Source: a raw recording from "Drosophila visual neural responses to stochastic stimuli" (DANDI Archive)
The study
The authors altered ion channel expression in single cell types of the fruit fly motion-detection circuit and asked how the timing of excitatory and inhibitory inputs relates to the speed tuning of the direction-selective T4 (light-edge) and T5 (dark-edge) neurons. Tm3 is an excitatory input to T4.

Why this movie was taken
It is one of many recordings across flies with manipulated input neurons and genetic controls, and was not chosen for what it shows. A living female fly overexpresses the potassium channel slowpoke in Tm3; T4 and T5 in the optic lobe carry GCaMP6f (brighter when calcium rises), imaged by two-photon at 930 nm. Left: fluorescence, fixed contrast. Right: dF/F against each pixel's 25th percentile in this clip, black -44.1%, white +507.0%, dim pixels damped. The clip covers 0 to 59.69 s in 195 frames (raw frames 1-780 of 12762, 4 averaged per frame, about 0.31 s each, assuming 13 Hz; the series header says 3 Hz, taken as an error). Visual stimuli were used in the session, but their content and timing here are not stored. Stored frames appear already motion-corrected, so black margins and jumps can occur; horizontal stripes or uniform flicker are probably stray stimulus light. 1 px smoothing, enlarged 2x; no bleaching correction; scale not recorded; orientation may be rotated or mirrored.

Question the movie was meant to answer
Does T4/T5 fluorescence change during this part of the session, and if so where, when and by how much?

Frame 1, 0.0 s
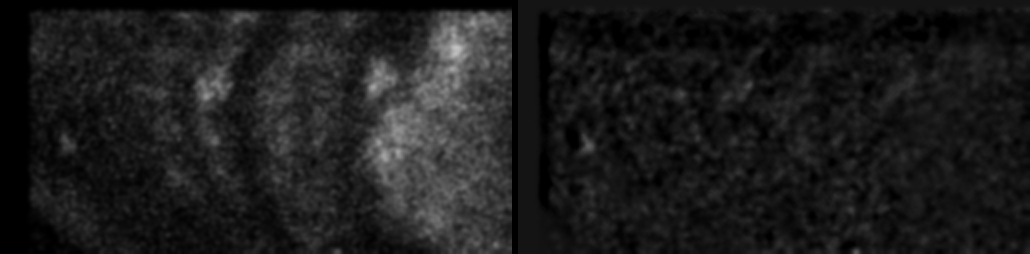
T4 and T5 are the fly's first strongly direction-selective neurons. From other work, T4 dendrites in the inner medulla combine excitation from Mi1 and Tm3 with differently timed inhibition, such as from Mi4, to detect moving light edges. T5 dendrites in the lobula do the same for dark edges, using other Tm cells. Both send axons to the lobula plate, where four layers each represent one motion direction. Preferred motion depolarises the cells, calcium enters through voltage-gated channels, and GCaMP6f brightens.

Slowpoke is a calcium-activated potassium channel, so extra copies in Tm3 probably alter how quickly its depolarisation ends, and thus the timing of T4's excitation. T5 should be affected less directly. A single clip without stimulus timing can show whether the cells respond, but not their speed tuning.

The neurons now sit near their resting calcium level: dF/F is low and grainy throughout, with one small brighter spot at the tissue edge that could be noise or residual motion. Resting GCaMP6f reveals curved neuropil bands, a few brighter patches, and a broad, brighter expanse with a rounded border. The bands probably include the layered T4/T5 processes, but which neuropil each represents is uncertain from this plane alone.

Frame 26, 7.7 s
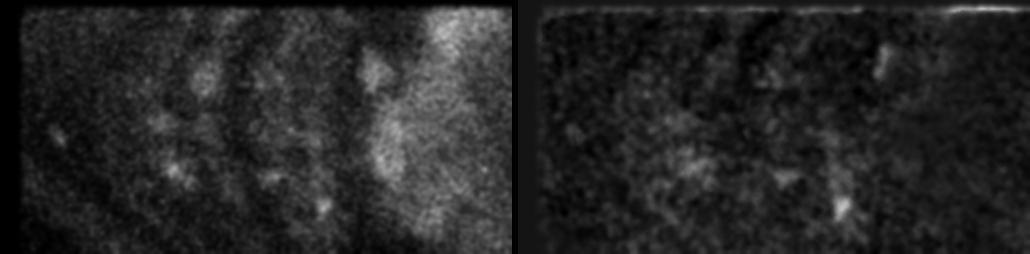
Small groups of T4/T5 processes have begun responding while most stay near rest. The first sign is at 7.1 s, a weak rise high in the outer band. By 7.4 s the lower parts of both bands brighten, and by 7.7 s several discrete patches are active there. The strongest, near the broad bright expanse, reaches about 300% dF/F, and a more diffuse cluster in the outer band about 200%. Weaker foci came and went at 2.5 and 3.7 s, the latter close to this cluster, but the bands were quiet again at 6.5 s, so the rise took about a second or less.

T4 and T5 are retinotopic, so scattered patches fit local motion driving a few columns. The foci remain after in-plane shifts are corrected, and the overall anatomy hardly changes, so calcium entry explains them better than refocusing. The dimmest tissue also starts to brighten at about 7.4 s, probably stray stimulus light, which would put a visual stimulus at this moment; spontaneous activity is therefore less likely, though not excluded.

Small displacement probably explains the crescent beside the bright upper patch. The broad expanse barely changes. The edge spot noted earlier is a persistent structure that moves with the tissue, so displacement explains it better than noise.

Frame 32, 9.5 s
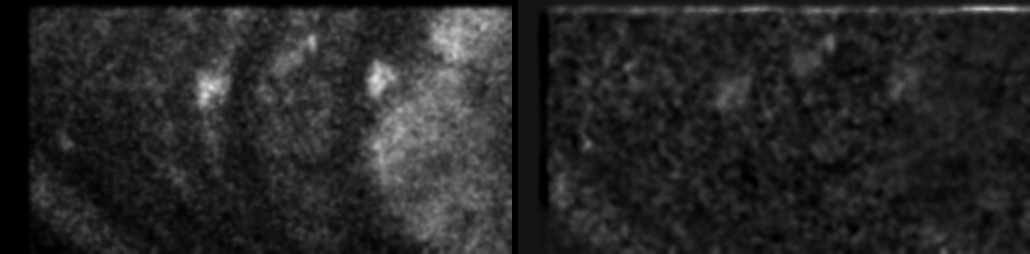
The T4/T5 response travels from the lower toward the upper end of both bands, then ends. In the outer band the active group sits low at 7.4 and 7.7 s and has moved to the middle and upper part by 8.0 s. In the inner band it shifts more gradually, from the lower end at 7.4–7.7 s through the middle at 8.0–8.3 s to a weak signal near the top at 8.6–8.9 s. Each place is active for only two or three frames, so calcium entry there probably lasted well under a second, with GCaMP6f decay accounting for part of the fading.

Parallel movement along two bands is what an edge crossing neighbouring retinotopic columns would produce, and it survives correction of in-plane shifts, which argues against refocusing as the main cause.

The upper inner band stays slightly raised through 9.2 s, so the modest foci there at 9.5 s continue that tail. The patch in the upper outer band and the patch beside the expanse have newly brightened by 9.5 s, by roughly 50–70% on average. A focus change could contribute to these compact patches, since the band at the lower corner is also entering. Slowpoke's effect on timing cannot be read from this without a control.

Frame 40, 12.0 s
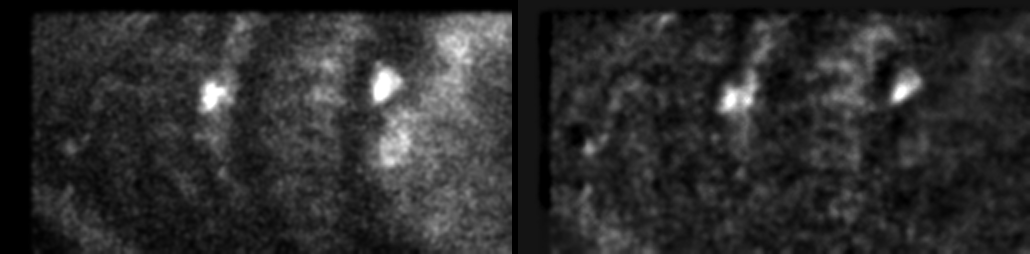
T4/T5 processes join a second, broader calcium response at about 12.0 s. Two compact patches lead into it: the outer-band patch stays raised by roughly 40–80% on average from 9.8 to 11.4 s, and the patch beside the broad expanse climbs to about 100% by 10.5 s and holds. The diffuse bands were quieter between: the upper inner band fades to near rest by 10.2–11.1 s, then rises at 11.7 s and reaches about 60% by 12.0 s, together with both patches.

Recruitment of separate bands fits a stimulus driving many columns, or T4 and T5 together. In four other flies of this series T4/T5 processes also brighten between about 11 and 14 s of the recording, including one control with an unmanipulated Mi1 driver, so this is probably a response to a shared visual stimulus rather than spontaneous activity.

The tissue shifts at 12.0 s, leaving dark flanks beside bright structures, and a second patch emerges as the expanse's border changes. This inflates the compact peaks: they approach the top of the dF/F scale, but local peaks are nearer 200% once the shift is corrected. The general background also rises, probably from stray stimulus light, so a part of the diffuse rise is not calcium.

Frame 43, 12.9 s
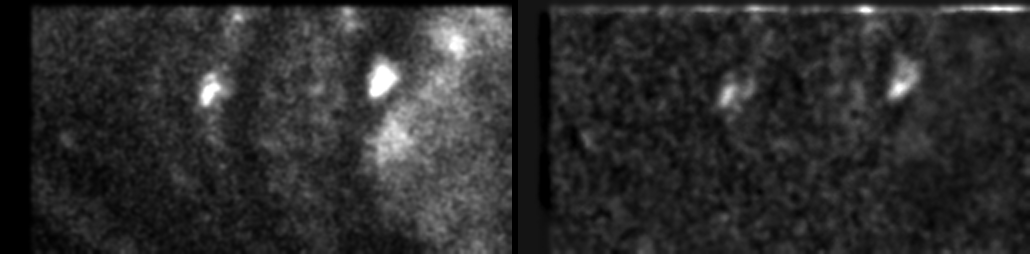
The wider T4/T5 response fades gradually, while two compact groups of processes stay bright. The strand running up the outer band dims first, close to rest by 12.6 s. The upper inner band falls from nearly 60% at 12.0 s to about 30% at 12.9 s, while the middle and lower parts of the same band still rise slightly until 12.6 s. That fits GCaMP6f decay after calcium entry eases near the top, with weaker drive or raised background light lower down; the dimmest tissue is also at its brightest around 12.3 s, so part of the lower rise is probably stray stimulus light.

The outer-band patch declines but remains clearly raised at 12.9 s, and the patch beside the expanse shows no fall, holding about 120–140% after in-plane shifts are corrected. These processes may be holding calcium longer, through continued local input or slower clearance. Alternatively, a displaced plane may bring brighter resting structures into view: the second patch at the expanse's border brightens with them by about 60% and stays, and the dark flank beside the inner patch shows that displacement continues.

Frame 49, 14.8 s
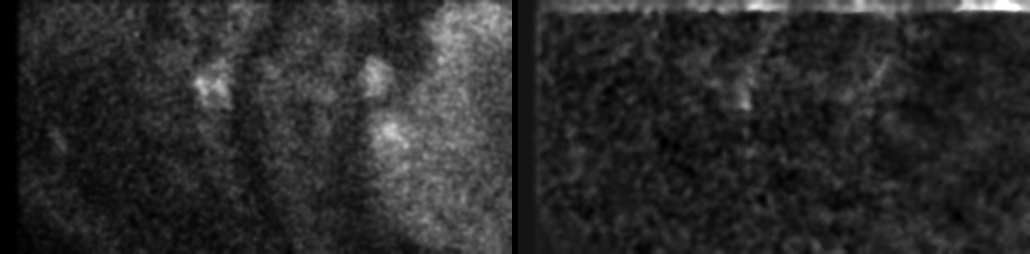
Most T4/T5 processes settle toward resting calcium from 12.9 to 14.5 s, with no new response along the bands. The outer-band patch eases to about 75% by 14.2 s and flickers up again at 14.5 s. The patch beside the broad expanse holds an average rise of about 110–140% up to 14.5 s once in-plane shifts are corrected; its apparent halving in dF/F comes from its peak sliding back over its own resting position.

At 14.8 s that patch dims within one frame to about 40%. In the same frame the second border patch loses its distinct outline, the expanse's edge changes shape and the tissue shifts sideways. Calcium clearance and GCaMP6f decay would not redraw resting anatomy, so the focal plane has probably moved, taking these structures partly out of view.

The drop therefore says little about when calcium falls. A plateau of several seconds in these patches could be sustained calcium or a plane held in a slightly different position; this clip cannot separate the two. The transient, diffuse rise of the inner band around 12.0 s remains the clearer neural signal.

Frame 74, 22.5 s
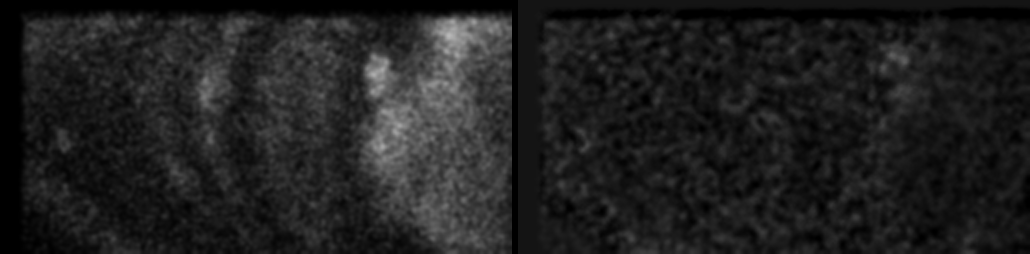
T4/T5 processes along the bands stay near resting calcium for most of this interval, then respond briefly at about 21 s. The patch beside the broad expanse regains its brightness at 15.1 s, about 100% above rest, and falls only at 16.0 s, so its dimming at 14.8 s was a passing displacement and its plateau outlasts it.

At 20.9 s a compact focus in the lower part of the band nearer the expanse reaches about 200–300% dF/F. By 21.2 s the signal there is more diffuse and the lower outer band joins weakly. It has halved by 21.5 s and is gone by 22.2 s, so this response lasted about a second.

The curved bands and the patch beside the expanse keep nearly the same shape throughout, so refocusing explains this rise poorly. The lower bands also brightened at 7.7 s, which strengthens the case that those processes do respond. The background begins to dim at about this time, probably as stray stimulus light decreases, so a stimulus reaching similar retinotopic columns would fit, but one fly's brief focus cannot exclude spontaneous activity.

By contrast, the small dF/F streaks along the expanse's edge at 16.0 and 18.5 s accompany tissue shifts and are probably displacement.

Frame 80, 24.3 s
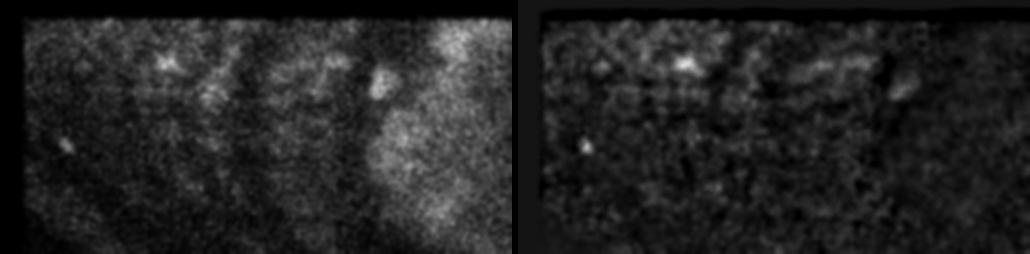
T4/T5 processes in the upper parts of two bands may be starting a calcium response at 24.3 s, after staying near rest from 22.5 to 23.7 s. A faint diffuse rise along the outer band at 24.0 s could be its onset. By 24.3 s a compact focus higher in that band reaches a few hundred percent dF/F, while the band nearer the broad expanse rises more weakly. The lower bands, active at 7.7 and 21.2 s, stay quiet, so if this is neural a different set of retinotopic columns is probably being driven.

The evidence is mixed, because the weaker signal is partly striped across both bands at the same level, as stray stimulus light or movement during the scan would produce. The compact focus is harder to explain that way, but tissue displacement could still contribute: the patch beside the expanse has a dark flank, and the persistent edge spot brightens too. The brief streaks at 23.1 s accompany a tissue shift and are probably not a response.

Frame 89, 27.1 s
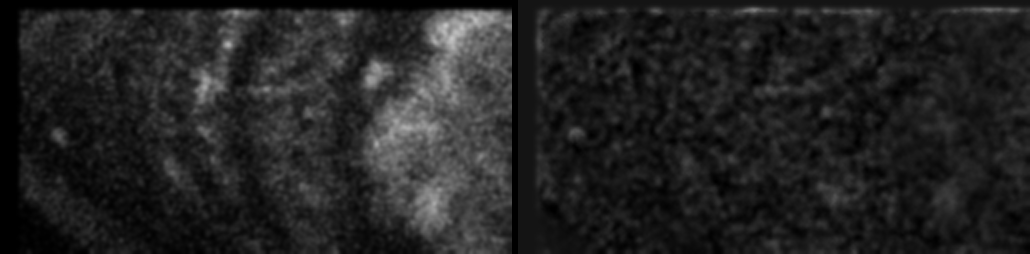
The T4/T5 response suspected at 24.3 s does develop, spreads along both bands and ends. At 24.6 s the upper outer-band focus broadens, while an adjacent strand and the upper part of the band nearer the broad expanse brighten. The stripes have mostly gone while these foci remain, so stray light cannot explain the foci.

The inner band peaks at 24.9 s, when its upper foci reach roughly 300–400% dF/F and its lower part, rising since 24.6 s, about 300%. In the outer band the activity moves toward the top, where it is greatest at 25.5 s while the earlier focus has faded. Signal then declines over about a second.

Three other flies of the series also respond between about 23 and 25 s, and the background is dimming here as stray stimulus light falls, so a moving dark edge, which T5 detects, is a plausible drive, though the stimulus itself is not recorded. Tissue displacement accompanies the sequence and may distort some of the apparent travel.

From 26.2 to 27.1 s the processes settle near resting calcium, with the curved bands still visible. A patch in the lower expanse, distinct from 24.9 s, stays visible with little dF/F, so it is probably mainly resting fluorescence brought into view.

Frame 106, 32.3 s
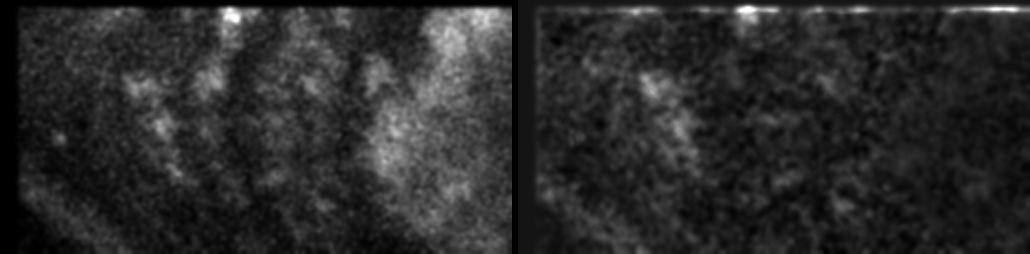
T4/T5 processes have begun another calcium response by 32.3 s, after resting from 27.1 to 30.8 s with the curved bands and the patch beside the broad expanse nearly unchanged. An oblique strand on the outer side of the outer band is active first: its lower part stirs at 31.4 s, the whole strand is diffusely raised at 31.7 s, and by 32.3 s its patches reach roughly 200–300% dF/F. The lower part peaks at 32.0 s and the upper part at 32.3 s, when a focus at the top of the neighbouring outer band also brightens. The inner bands change only weakly.

Successive patches along one strand fit drive to a row of neighbouring retinotopic columns. The background brightens at the same moment, probably from stray stimulus light, and four other flies of the series, including a control, begin responding between about 32 and 33 s, so a shared visual stimulus is the likely cause.

Refocusing contributes less than calcium entry here. The modest displacement streaks at 31.4 s precede the main rise, and the strand's signal lasts several frames after in-plane shifts are corrected, although by 32.3 s the expanse's border and the patch beside it have changed shape. The edge spot stays dim in dF/F.

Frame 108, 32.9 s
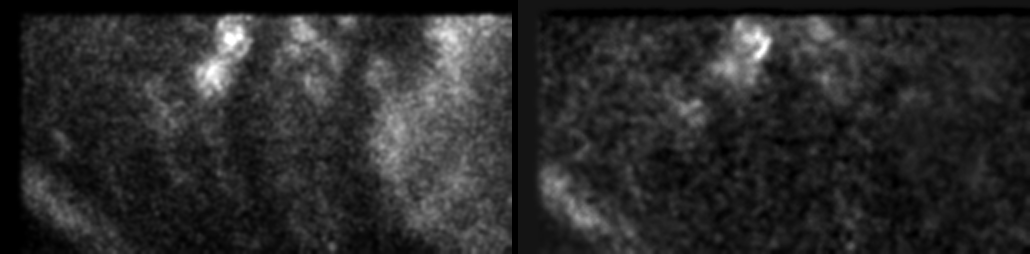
T4/T5 activity passes from the oblique strand to the top of the outer band and then begins moving down it. The strand's patches shrink to one main focus by 32.6 s and are weaker by 32.9 s, a decline GCaMP6f decay allows. Meanwhile the focus at the top of the outer band reaches about 400% dF/F or more at 32.6 s and stays near that level at 32.9 s, when the patch just below it brightens too. The upper inner band rises in parallel, to roughly 300% at its strongest points.

The start near the top of both bands together fits an edge reaching the same retinotopic columns in each. Both foci last at least two frames and remain after in-plane shifts are corrected, so calcium entry is the main cause, even though the sharp crescent beside the upper focus probably comes from displacement.

The patch beside the expanse changes little, but the corner band strengthens and the expanse's outline alters, so the imaged plane is also shifting and the peak sizes are only approximate.

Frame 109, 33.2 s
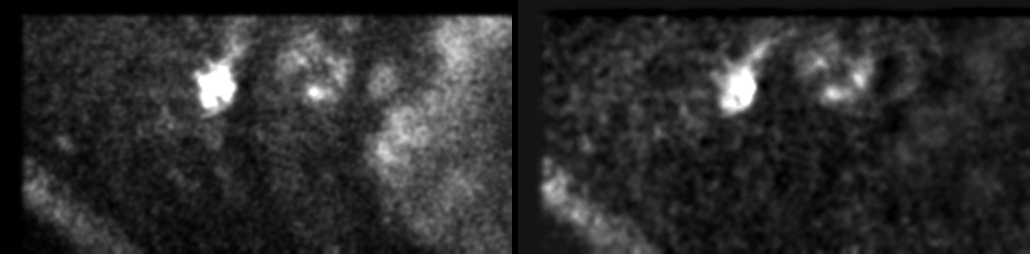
T4/T5 activity moves down both bands together, and the processes of the upper outer band reach their strongest calcium response so far. The patch that was rising diffusely at 32.9 s now exceeds the top of the dF/F scale and is also saturated in fluorescence. No resting structure seen earlier was this bright over such an area, so displacement alone is an unlikely source. A thin process runs up from it, perhaps a neurite or bundle linking it to the region above, though its identity is uncertain.

The inner band joins in: its upper part becomes a loose ring of foci, the brightest at the lower side. The active zone has shifted downward in each frame since 32.6 s, by similar amounts in the two bands. The region at the top of the outer band has dropped to less than half its level one frame ago but is still raised, as expected of calcium that is clearing behind a moving front.

Parallel travel in two bands fits a moving edge crossing retinotopic columns, and in other flies of the series activity also runs along the bands at this time. The expanse's border is redrawn in the same frame, so some change of plane is mixed in and the peak size is uncertain, but refocusing would not readily create the same progression in both bands.

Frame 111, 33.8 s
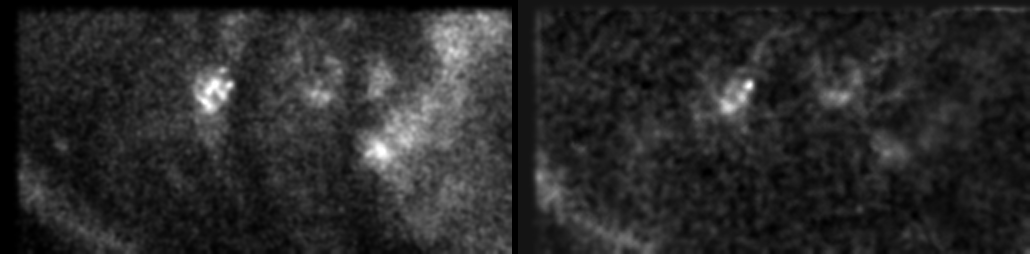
The upper outer-band processes are now ending their strong calcium response. The patch stays saturated at 33.5 s, then by 33.8 s falls to little more than half of its measured rise. It keeps nearly the same position throughout, and the resting patch by the inner band also stays visible. Stopped calcium entry followed by clearance and GCaMP6f decay therefore fits this fall, which supports a real response.

As saturation lifts, the patch resolves into about three bright foci, perhaps separate varicosities or neurites of several T4/T5 cells. The thin process above it and the inner band's ring had already weakened by 33.5 s, so the patch outlasted them, through longer drive or simply a higher peak.

Refocusing has not stopped: the expanse's border patch sharpens at 33.5 s, rising by about 70%, probably in part resting fluorescence coming into view.

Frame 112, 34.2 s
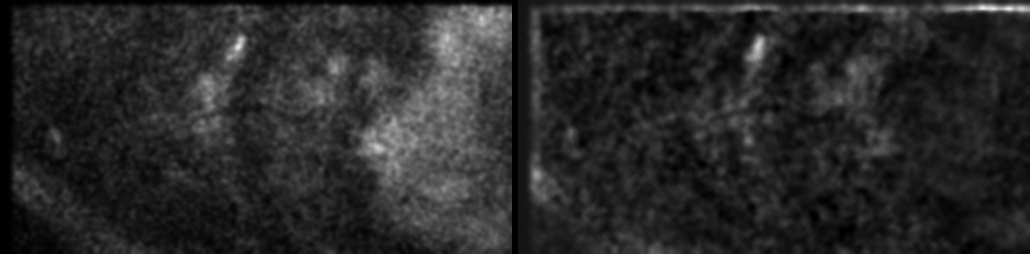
T4/T5 activity has probably not jumped to a new group of processes. The calcium response is ending, and the imaged plane has moved again in the same frame. The three foci of the outer-band patch disappear, leaving only a dim, diffuse rise of about 30%. At the same time a compact focus above them reaches roughly 200–300% dF/F.

The patch loses more than three quarters of its rise in about 0.3 s. In mouse dendrites GCaMP6f takes roughly that long to lose only half (derived from PMC5138832), and the broad expanse and corner band change shape in the same frame, so displacement probably hastens this loss. The preceding saturation over two frames, and the passage of activity down both bands before it, still favour a real response.

The upper focus could be a process that stayed active out of view, a newly driven one, or resting fluorescence brought back into the plane. The inner band's lower focus also gives way to weak, scattered signal, about 20% on average, so no new broad response is evident.

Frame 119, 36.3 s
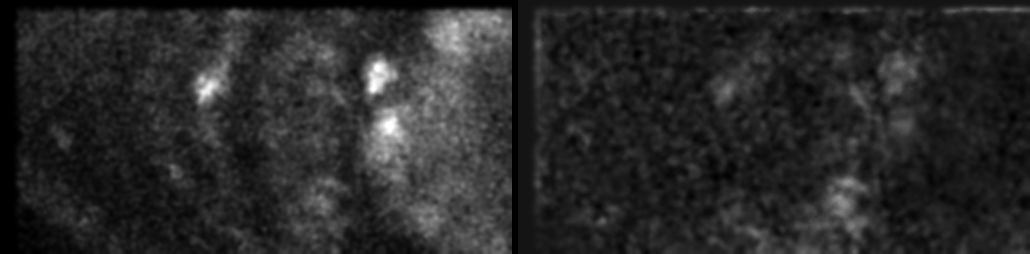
T4/T5 processes return to rest by 34.5 s and have begun a new, moderate calcium response by 36.3 s. The compact upper focus vanishes within one frame after 34.2 s, then a similar sharp point flashes at nearly the same place in a single frame at 35.4 s. Such on-off behaviour suits a small process near the edge of the imaged plane better than a newly driven group. By 34.8 s the curved bands and the patch beside the broad expanse are distinct again with almost no dF/F, so they show resting fluorescence.

The lower inner band starts to rise at 36.0 s, and by 36.3 s forms a diffuse cluster at roughly 250% dF/F, about 75% on average over that part of the band. The outer-band patch and the patch beside the expanse also brighten, by a similar average amount, while keeping nearly the same position. Calcium entry fits the lower-band rise better than refocusing; those processes also responded at 7.7, 20.9 and 24.9 s, and one other fly of the series is active in its bands from 36.0 s.

The expanse's border patch strengthened from 35.7 s, when the edge spot flared with a tissue shift, so part of its gain is probably displacement.

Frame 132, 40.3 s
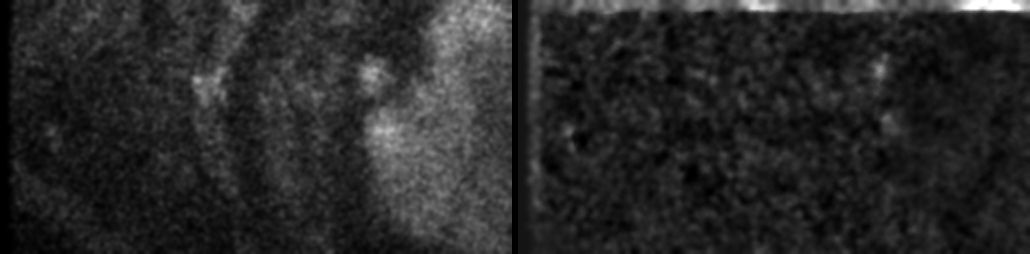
The lower inner-band T4/T5 processes end their calcium response gradually, while most other processes return to rest. Their cluster peaks at 36.6 s, is about half as strong by 37.2 s, and nears background by 38.2 s. The patch beside the broad expanse and the border patch below it stay in view throughout, so a large refocus is unlikely. Calcium clearance and GCaMP6f decay, perhaps after some lingering input, fit this fade, making it one of the clearer responses so far.

The outer-band patch and the patch beside the expanse behave differently. The first flickers, dimmer at 38.2 s but raised by about 80% again from 38.8 to 39.7 s, while the second stays about 70–105% above rest until 40.0 s. By 40.3 s both have dimmed within one frame, the border patch blends into the expanse, and the expanse's edge is redrawn, as at 14.8 s.

The plane has probably moved again, so this abrupt loss does not time the end of any calcium signal. A plateau of several seconds in the same patches also followed the 12.0 s response; sustained calcium and a repeated shift of the imaged plane would both fit.

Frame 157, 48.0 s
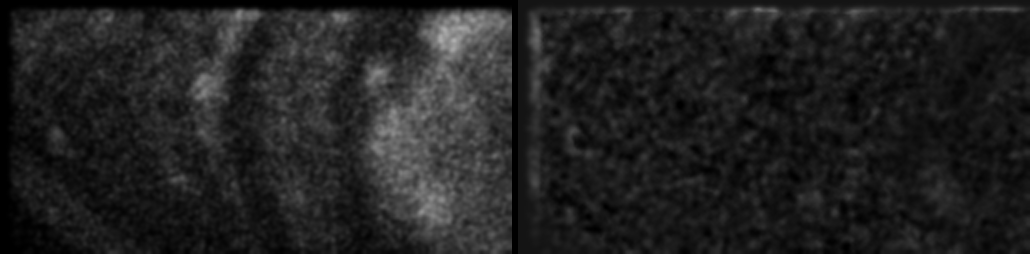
T4/T5 processes rest near baseline calcium for most of this interval, apart from one brief, moderate response from 44.9 to about 46.2 s. It starts at the very top of the outer band at 44.9 s, with foci of roughly 200% dF/F, and the top of the inner band brightens with it. By 45.5 s the signal lies somewhat lower in the inner band and beside the resting outer-band patch, while the lower bands, active at 36.3 s, stay quiet. By 46.5 s it is gone, so it lasted about 1.5 s.

This short downward shift in both bands fits an edge crossing a few retinotopic columns. The background dims at about this time, probably as stray stimulus light decreases, and three other flies of the series respond between about 44.5 and 47.5 s, so a shared stimulus is likely. The weak diffuse signal stops at a nearly level border across both bands at 45.5 s, so movement during the scan may shape it, but the discrete foci persist over several frames and the expanse's border keeps its form, which argues against a large refocus.

The patch beside the broad expanse is bright from 42.8 to 44.3 s with little dF/F, so this is mostly its resting fluorescence. It dims by 48.0 s as another patch emerges in the lower expanse, probably through slow focal drift.

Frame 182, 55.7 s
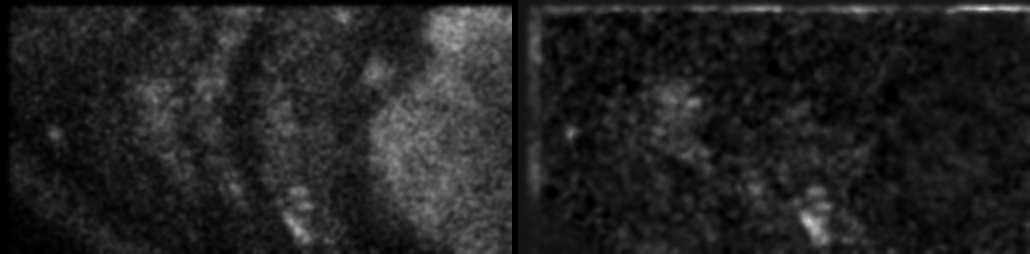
T4/T5 processes respond twice in this interval, first from 48.6 to about 51 s and then from 55.4 s. In the first response the lower inner band rises at 48.6 s and is joined from 49.2 s by a focus midway along the band. Local peaks reach roughly 200–300% dF/F, the signal holds until 50.2 s, and it fades to background by 51.7 s. This is longer than earlier responses, so input probably continued for a second or more before calcium entry stopped and GCaMP6f decayed.

After rest from 52 to 55.1 s, a compact group in the lower inner band rises at 55.4 s and reaches about 300% at 55.7 s, while processes on the outer side of the outer band brighten more diffusely. The patch beside the broad expanse keeps its form, which favours calcium entry. However, the lower expanse patch, bright since 48.6 s, has faded, so slow focal drift may contribute to the long-term changes. The background begins to brighten at 55.7 s, probably from stray stimulus light, so the second response coincides with a change on the screen.

The lower inner band also responded at 36.3 s, so these processes are repeatedly recruited. Activity in separate bands would fit drive to T4 and T5 together, but the cells are not identified.

